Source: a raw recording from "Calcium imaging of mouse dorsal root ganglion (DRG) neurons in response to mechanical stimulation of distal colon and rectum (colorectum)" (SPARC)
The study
The authors image whole mouse dorsal root ganglia (DRG), ex vivo and still connected to the distal colon and rectum, to characterise how colorectal sensory neurons respond to mechanical and chemical stimuli and where they lie.

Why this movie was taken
It is one of many recordings made to find responding neurons across ganglia, mice and stimuli. This is the T12 ganglion of a 20-week male (zymosan group). VGLUT2 neurons express the calcium sensor GCaMP6f (brighter when calcium rises); widefield. The stimulus, read from the file name, is probably graded distension (15 to 60 mmHg); onset times are not recorded. Only a small share of a ganglion's neurons serve the colon. Top: fluorescence as deposited, reduced in size. Bottom: same field, aligned, showing each spot's rise over baseline relative to its surroundings (black none, white 4%), lightly smoothed; it hides field-wide changes, and movement, focus shifts, debris or dust can light it up. 175 frames cover about 35 s (timing inferred from this mouse's other recordings); one frame in 12 was kept, so brief events may be missed. Scale unknown.

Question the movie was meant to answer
Do any neurons in this ganglion change their calcium signal during the recording, and if so, where and when?

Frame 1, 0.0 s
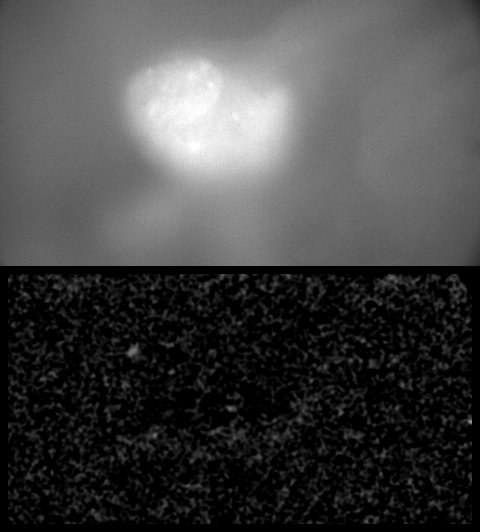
This is a thoracic sensory ganglion, a cluster of cell bodies whose axons run out to peripheral tissue and back into the spinal cord. Only a few of its neurons supply the colon and rectum. When distension stretches the gut wall, mechanosensitive channels in those few endings depolarise them, and action potentials travel along the axon to the ganglion. Spikes entering a soma open voltage-gated calcium channels, and GCaMP6f in the VGLUT2 neurons brightens as calcium binds it. The recording probably asks which somata respond to graded pressure, and whether they do so at low or only at high, potentially noxious, pressures. Zymosan, used elsewhere to sensitise colonic afferents, may have shifted those thresholds.

The ganglion's resting glow is strong, with individual somata resolved mainly in the upper-left lobe and blurred elsewhere, while paler bands leading away are probably nerve or root. Resting brightness reflects sensor expression, depth and baseline calcium, so a bright soma is not necessarily a firing one. Most of the ganglion shows no local rise over baseline. One faint patch lies at its upper-left margin, with a weaker one in the lower right interior. The first could be a neuron already slightly active, but at a steep tissue edge slight movement would look the same, so neither counts yet as a response.

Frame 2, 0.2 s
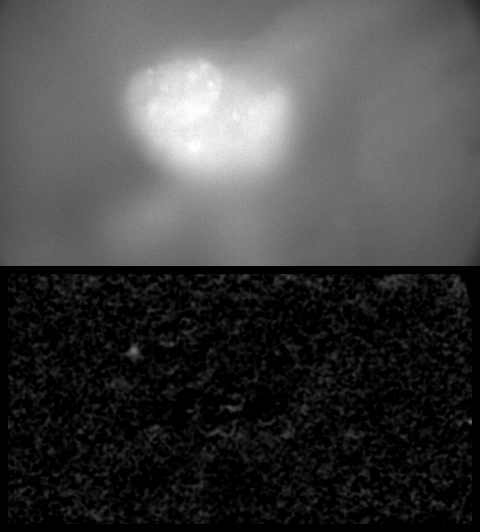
The ganglion stays essentially quiet over this fifth of a second, with no neuron newly raising its calcium. The patch at the upper-left margin holds its place and looks a little rounder and more compact, while the weaker one in the lower right interior flattens into a faint streak unlike a soma.

Persistence at one spot makes random noise a poor explanation for the marginal patch and fits one cell body holding slightly raised calcium. GCaMP6f typically takes a few hundred milliseconds to dim after a burst of spikes, and a soma clears calcium slowly, so activity before the recording began could still show here. A small, steady displacement of the tissue edge would persist just as well, so this remains a candidate neuron only. A decay, or a fresh rise from that same spot, would favour firing. Nothing yet ties it to distension.

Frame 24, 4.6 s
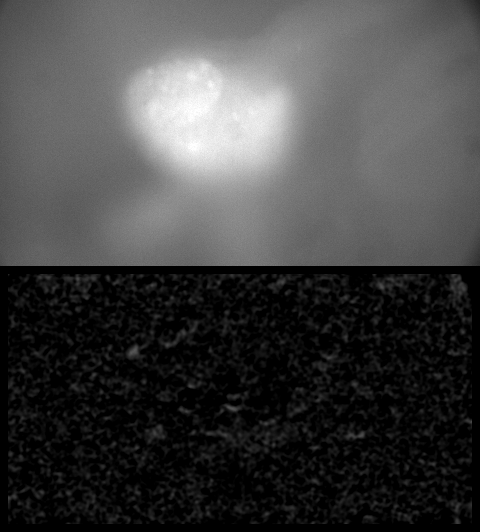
No neuron in the ganglion produces a clear calcium rise over these four seconds, so if distension has begun, it has not yet recruited any soma visible here. The patch at the upper-left margin stays in one place and sinks slowly, from about 1.4% to 1.1% over baseline, with no step up. That is too slow for a single burst fired before the recording, because GCaMP6f in DRG somata follows separate spikes at up to 4 Hz (PMC6513768). Thinning low-rate firing could do it, but so could slow bleaching, which gradually dims the whole ganglion.

Thin curved streaks beside the upper-left lobe and in the lower interior are not cells filling with calcium, which should brighten as compact, rounded bodies. The resolved somata hold their positions throughout, so the tissue is not moving now either. The same rings recur at the same places in another recording of this ganglion, as expected of dust on the optics seen against tissue that lies slightly off its average position.

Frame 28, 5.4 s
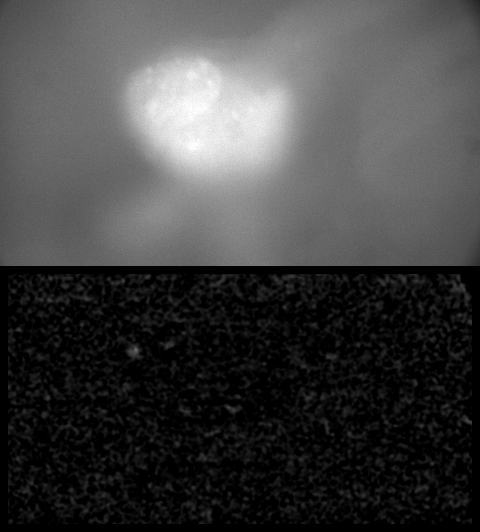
The whole ganglion begins to slide, by roughly a tenth of the marginal patch's width in half a second, and still no neuron shows a clear calcium response. Resolved somata move together toward the upper side from about 4.9 s, having stayed put until then, so this is tissue movement rather than a return to rest. Gut contraction or filling could pull on the attached nerve, but nothing here reports the cause. The curved streaks by the upper-left lobe and in the lower interior fade together as the tissue moves relative to the dust that probably makes them. Separate neurons would rarely lose calcium in such concert.

The patch at the upper-left margin behaves differently: it keeps its place on the tissue and stays near 1.1%, neither brighter nor dimmer. An edge artefact should have changed with this slide, so one soma with modestly raised calcium, perhaps blurred by depth, becomes somewhat more plausible. Uneven bleaching remains possible, and with no abrupt rise nothing links the patch to gut distension.

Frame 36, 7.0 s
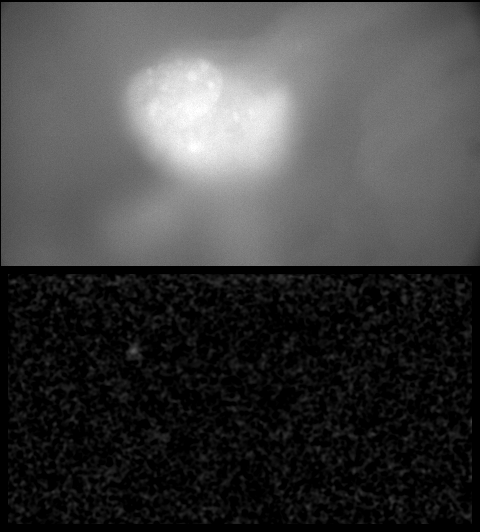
The ganglion slides a little further the same way and then holds its new position, and one spot at the upper-left margin is now the only place with a local signal above baseline. The short patch inside the upper-left lobe and the streaks in the lower interior fade into the background over these 1.6 s, because the tissue now lies close to its average position over the dust; no new soma brightens.

The marginal spot stays compact and fixed on the tissue while sinking slightly, to about 0.9–1%. Its indifference to a slide that removed the border signals makes movement a poor explanation and favours one soma with slightly raised calcium. If so, sparse ongoing spiking probably lets in nearly enough calcium to balance pumping and buffering. But the signal has no onset, and a spot bleaching faster than its neighbours could sink in the same way. This is still not a demonstrated distension response; colonic neurons here are either unstimulated, below threshold or out of view.

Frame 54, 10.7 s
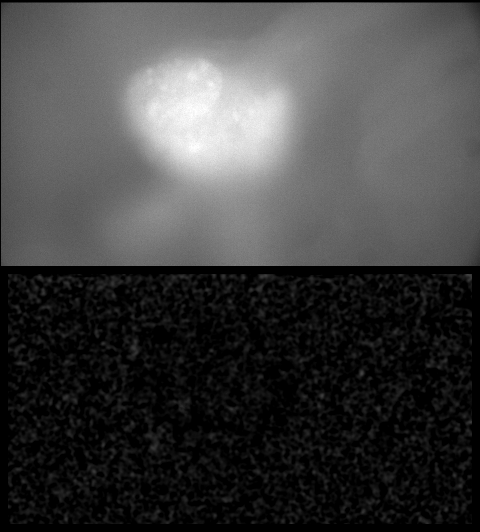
The ganglion stays quiet over these 3.7 s: no soma shows a calcium rise that lasts, so there is still no sign of colonic afferents being recruited by distension. The upper-left marginal spot is the only recurring local signal, and it ends fainter and drawn out, at about 0.6–0.7% over baseline. A brief recovery near 9 s only interrupts a decline that has run since the recording began.

If this is a neuron, its firing may be thinning out, letting pumps and buffers bring calcium gradually back toward rest. Yet it shows no sharp rise followed by a fall, as a burst of spikes would normally produce with GCaMP6f. Bleaching slightly faster than its surroundings would give the same slow descent, and the steady course makes that at least as likely as tonic firing. Faint patches in the lower interior, one clearest at 8.9 s, come and go at or below 0.6% and do not yet identify other active neurons.

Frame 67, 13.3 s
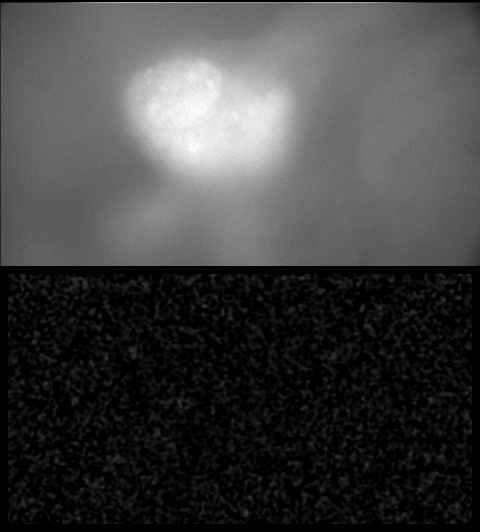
One small cell body near the lower edge of the upper-left lobe may have fired briefly: a compact spot appears there by 12.1 s, reaches about 2% over its surroundings at 12.5–12.9 s and is fading by 13.3 s. Bright resting somata nearby do not change with it, so movement is a poor explanation. A short run of spikes probably let calcium in through voltage-gated channels, and pumps and buffers cleared it within about a second once firing stopped, a course GCaMP6f can follow.

A broader, weaker signal strengthens in the lower interior, close to the ganglion's brightest resting patch, by 11.1 s, stays through 12.5 s and has nearly gone by 12.9 s. It rises by well under 1%, and the ganglion slips slightly over the dust during the same seconds, so that signal is less secure. The upper-left marginal spot continues its slow decline, to about 0.5%. Nothing ties any of these to distension.

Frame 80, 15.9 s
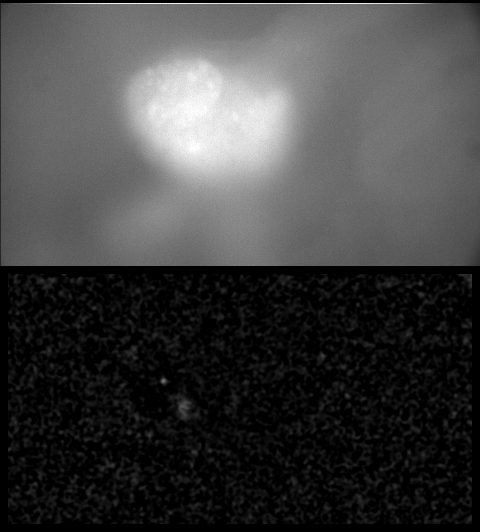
Two places in the ganglion now gain calcium over a couple of seconds, the best evidence so far for firing neurons. The compact spot near the lower edge of the upper-left lobe, lost by 14.3 s, returns at the same point from 14.5 s and climbs unevenly to about 3.4% over its surroundings at 15.9 s. The lower-interior site by the brightest resting patch rises again from about 14.1 s and reaches a little over 1%, more than in its earlier blip.

A gradual climb fits repeated spikes whose calcium entry outpaces clearance, rather than one brief burst. The compact spot looks like one soma in focus. The other signal is broad and uneven, as a soma blurred by depth or several neighbouring cells would be; a deeper-focus recording of this ganglion shows compact active bodies at that place. The tissue holds still during both rises, which argues against movement. Staggered thresholds under rising pressure are possible, but without stimulus timing that is a guess. The marginal spot does not join them.

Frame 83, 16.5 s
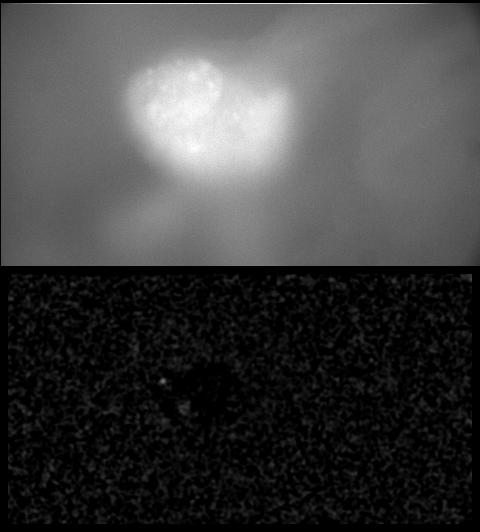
The compact soma near the lower edge of the upper-left lobe holds its calcium at about 3–4% over its surroundings, so it is probably still firing often enough for calcium entry to match clearance. The broad lower-interior signal appears to lose about half of its rise in 0.6 s, but that loss need not be calcium leaving the cells.

A rounded zone about 2% dimmer than its surroundings enters from the lower-left side at 16.1 s, lies beside and partly over the lower-interior site at 16.3 s, and reaches the ganglion's centre by 16.5 s. Somata would not dim in such a quick sweep, and the resolved somata hold their places and sharpness, so the ganglion is neither moving nor refocusing. Something drifting through the bath above the tissue, shading it as it goes, is the likeliest cause. The broad signal fades just as this shade arrives, so no slowing of firing can be read from it. The compact spot stays round and steady throughout, with no known link to distension.

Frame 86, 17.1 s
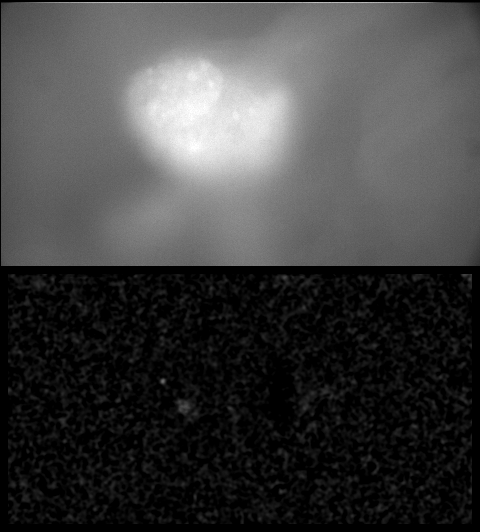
Both candidate sites still carry raised calcium. The lower-interior signal is back by 16.7 s, just as the dimmer zone moves off it, and remains through 17.1 s with only a slight weakening, so its apparent fall was shading rather than calcium clearance. That zone crosses the ganglion steadily in one direction, reaching the right margin by 17.1 s, while the lobes and resolved somata hold their places, as expected of a shadow from something drifting through the bath.

The compact soma below the upper-left lobe stays round and fixed, dipping to about 2.4% at 16.7–16.9 s and recovering to about 3% by 17.1 s. Continued spiking probably sustains calcium entry at both sites, since GCaMP6f in these somata would otherwise fall within a second or two. The lower-interior signal is still too broad to assign to one cell, and several cells below the focal plane would look like this. No further soma joins them.

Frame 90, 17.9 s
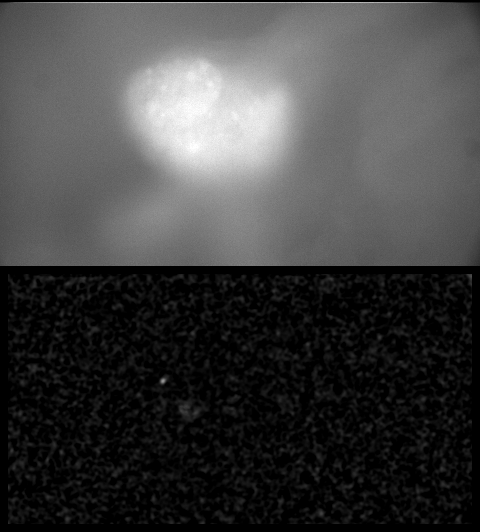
The compact soma near the lower edge of the upper-left lobe is gaining more calcium. Its signal climbs from about 3.2% to 4.5% over its surroundings, mostly by 17.7 s, and stays at the same place through 17.9 s. Calcium entry is therefore probably outpacing clearance again, as expected if the neuron fires faster or its spikes keep adding calcium. This second step makes slow clearance of the earlier rise a poor explanation on its own. The spot ends slightly elongated, but bright resting somata nearby show no matching rise, so movement does not explain the gain.

The lower-interior signal weakens only slightly and broadens, its centre moving a little away from the lobe. The passing shadow left the ganglion by about 17.3 s and cannot account for this. Active cells lying side by side below the focal plane, one fading while its neighbour persists, would do so, and a deeper recording of this ganglion shows two such bodies here; scattered light or a small focus change remains possible. No other neuron joins, and distension remains an unproven cause.

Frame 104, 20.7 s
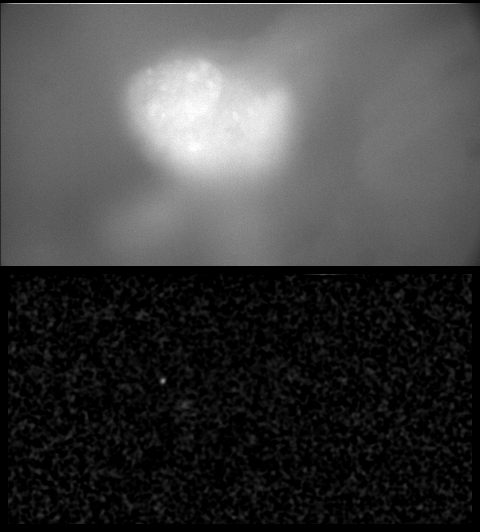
The compact soma near the lower edge of the upper-left lobe fires in bouts: its calcium falls and returns at the same point more than once. Its signal drops from more than 4% over its surroundings at 17.9 s to about 1.3% by 18.3 s, recovers to about 3.4% at 18.7 s, sinks to about 1% at 19.3–19.7 s, and is back near 4.9% at 20.3 s. Bursts of spikes separated by pauses suit this. Drops within half a second are not too fast for the sensor, because GCaMP6f in colorectal DRG somata separates spikes at up to 4 Hz (PMC6513768). Resting somata nearby stay within about 1% and the spot keeps its position, so tissue movement or drifting dust is unlikely. With five frames kept per second, single spikes cannot be counted.

The lower-interior signal fades and broadens without following the spot, and a second very faint haze appears between it and the lobe around 19 s. Deep, blurred neurons could give both, but neither resolves into one soma.

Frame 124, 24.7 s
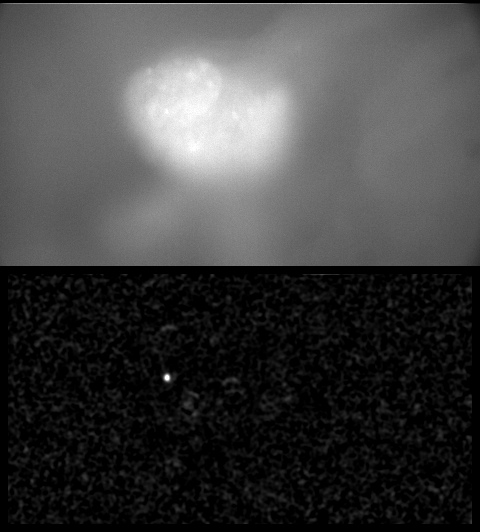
A second small neuron, immediately beside the first, now takes over as the ganglion's strongest signal. The first spot fades from more than 4% to about 1% by 21.7–22.3 s. At 21.9–22.1 s a new spot appears about a spot's width away, toward the ganglion's upper right, while the first is still faintly lit. It holds at 2–3% until 23.1 s, jumps to about 7% by 23.5 s and exceeds 8% at 24.7 s, without moving.

The brief overlap, with each spot fixed on the tissue, favours two neighbouring somata over one drifting particle. In a shear recording of this ganglion both places light up, at times together, as two stationary cells would. A weak start and then an abrupt climb suit a few spikes followed by faster firing that adds calcium quicker than it is cleared. Faint arcs near the end mark a further small slip of the tissue over dust, which leaves bright resting somata nearly unchanged. The lower-interior haze persists at about 1%.

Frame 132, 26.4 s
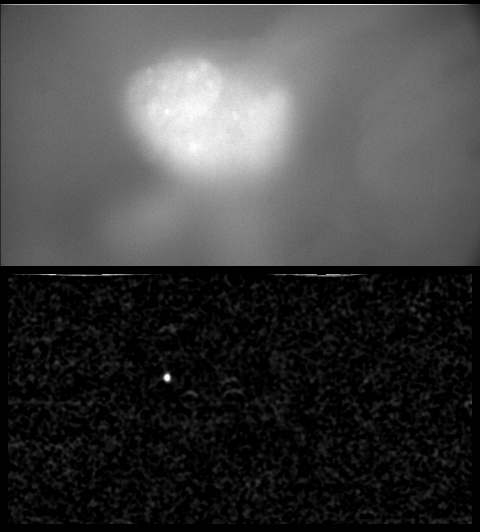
The neuron near the lower edge of the upper-left lobe holds raised calcium rather than recovering from one burst. Its signal stays in one place at 8–10% over its surroundings for all 1.7 s, above what the display can show, and is still creeping upward. Repeated spikes would keep calcium entering as fast as pumps remove it. The soma is scarcely distinguishable in the resting fluorescence, so it probably has little calcium or sensor signal at rest; that is no objection to a neuron. Its fixed position makes a freely drifting particle unlikely.

The ganglion also slips slightly further in the direction it has moved before, and arcs appear in the lower interior where dust probably lies, as the haze there fades. That fade is therefore hard to read as calcium. Bright resting somata change by about 1% or less with the slip, so it cannot produce the spot. No other soma joins, and distension remains unproven as a cause.

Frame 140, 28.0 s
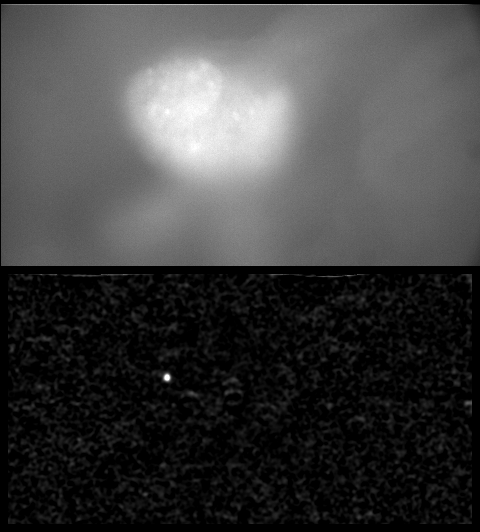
The neuron near the lower edge of the upper-left lobe keeps its calcium high, with no sign of recovery. Its signal stays round, in one place and around 9–10% over its surroundings, levelling off after about 27 s. More than three seconds without decline means spikes are still arriving, since GCaMP6f in these somata would otherwise fall within a second or two. A smooth plateau fits firing too fast to resolve: in colorectal DRG neurons spikes at 8 Hz no longer separate but keep the signal raised (PMC6513768). A sustained response to held stretch is plausible, although muscular afferents of the splanchnic pathway, which reaches T12, adapt faster than pelvic ones (PMC6288476); no stimulus timing confirms one here.

Faint arcs above the spot strengthen around 27.2–27.4 s and then largely fade, while the spot does not follow them. Bright resting somata also stay steady, so displacement is not the cause. No second soma is recruited.

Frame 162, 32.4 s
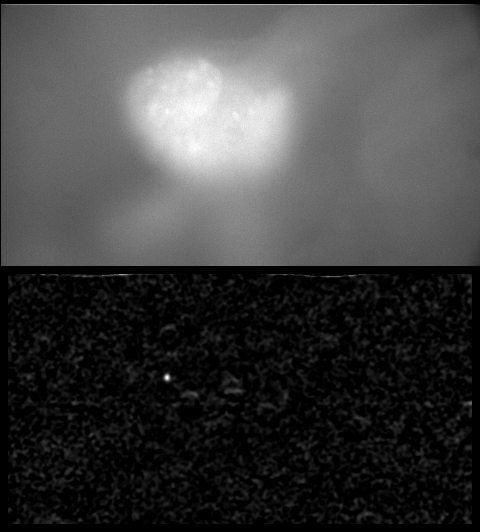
The neuron near the lower edge of the upper-left lobe starts to lose calcium after about seven seconds of sustained signal. Its spot stays round and fixed at 8–10% over its surroundings through about 31.6 s, then falls to about 7% at 32.0–32.2 s and 6% at 32.4 s; the display, which saturates at 4%, shows this as shrinkage to a small core. Spiking has probably slowed or stopped, so pumps and buffers now remove calcium faster than it enters. An adapting afferent could do this, as could falling gut pressure, but neither can be tested without stimulus timing.

The arcs in the lower interior persist unchanged while the spot falls. They lie where dust probably marks the optics and show only that the ganglion keeps its displaced position, so the spot's decline owes nothing to movement. No second soma shows a compact rise.

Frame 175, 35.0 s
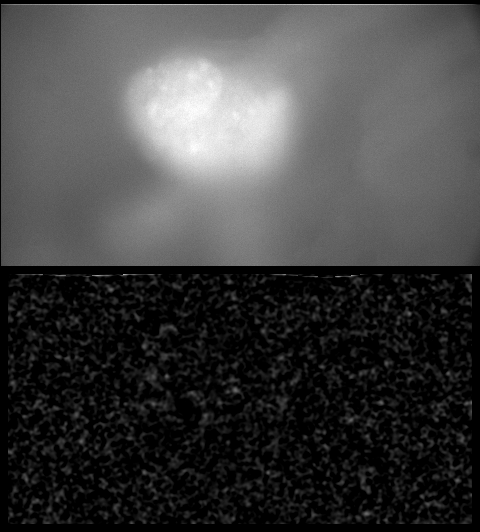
The neuron near the lower edge of the upper-left lobe is clearing its calcium. Its spot stays in place and falls from about 6% over its surroundings at 32.8 s to about 3% by 33.6 s and roughly 2% by 34.4–35.0 s. That last level still lies above the resting flicker, so recovery is incomplete when the recording ends. Firing has probably stopped or become sparse, letting pumps and buffers outpace calcium entry. The fall has a time constant of about two seconds, slower than the dips GCaMP6f can follow here, so it probably reflects somatic clearance after a long load, or firing that tails off.

The arcs on nearby structures persist while the spot fades, so displacement does not explain it. Stepwise climb, plateau of several seconds and graded decay at one fixed point make this the recording's best neuronal response, from about 22 s to the end. No second soma responds now, and without stimulus timing distension remains only a possible cause.

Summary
Colorectal afferents keep some of their cell bodies in this ganglion. Stretch of the gut wall can trigger spikes that travel to the soma, where calcium enters and GCaMP6f brightens. Most of the ganglion stayed quiet. A compact soma near the lower edge of the upper-left lobe lit briefly at 12.1–13.3 s, then fluctuated from 14.5 to about 22 s, peaking at 4–5% over its surroundings near 17.8 and 20.3 s. A neighbour about one spot's width away appeared at 22 s, jumped to about 7% by 23.5 s, held 9–10% from about 27 to 31.5 s and decayed with a time constant of about two seconds, still near 2% at the end. Sustained spiking probably held its calcium up until clearance won. A broad lower-interior signal of about 1% was strongest at 14–18 s and probably comes from deeper neurons. The upper-left marginal spot sank slowly from 1.4% to nothing by about 25 s. The ganglion slid slightly one way from 4.9 s; arcs mark probable dust on the optics, and a shadow crossed at 16–17 s.

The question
Largely answered. Two neighbouring neurons near the lower edge of the upper-left lobe changed their calcium, one from about 12 to 22 s, the other from about 22 s to the end; 7.0 s (quiet), 20.3 s, 24.7 s and 33.4 s show it. Both appear in the deposited fluorescence as well as the processed view, keep fixed places on the tissue, overlap briefly near 22 s, and rise while resting somata nearby vary by about 1% or less. The same two places light up in a shear recording of this ganglion, at times together, so one moving particle is very unlikely. The lower-interior signal is a probable deep response; the marginal spot shows none. Without stimulus timing, none can be assigned to distension.

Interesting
First, the two neurons were active in sequence for about 20 s in all. This group's published protocol raises pressure through 15, 30, 45 and 60 mmHg in 5-s steps (PMC6513768), also 20 s, so a lower- and a higher-threshold afferent could have been recruited in turn. My confidence is low, because the timing is inferred and the first neuron stopped as the second began. Repeats with recorded pressure would test it.

Second, both neurons were also active during the shear recording. Either they respond to flow as well as stretch, or they fire without a stimulus. Single-fibre work in mice finds muscular-mucosal afferents only in the pelvic pathway (PMC6288476), not the thoracolumbar one, so ongoing firing, perhaps after zymosan, is at least as likely. Long unstimulated recordings in zymosan and saline mice would separate these; a sodium-channel blocker on the nerve would show whether the spikes start in the gut.

Third, the blurred signals may be real neurons out of focus. Recordings of this ganglion at another focus show compact active bodies at the lower-interior site and a later rise at the marginal one. I have moderate confidence for the first and low for the second, whose slow fade could be bleaching. Imaging both depths during one distension would settle it.

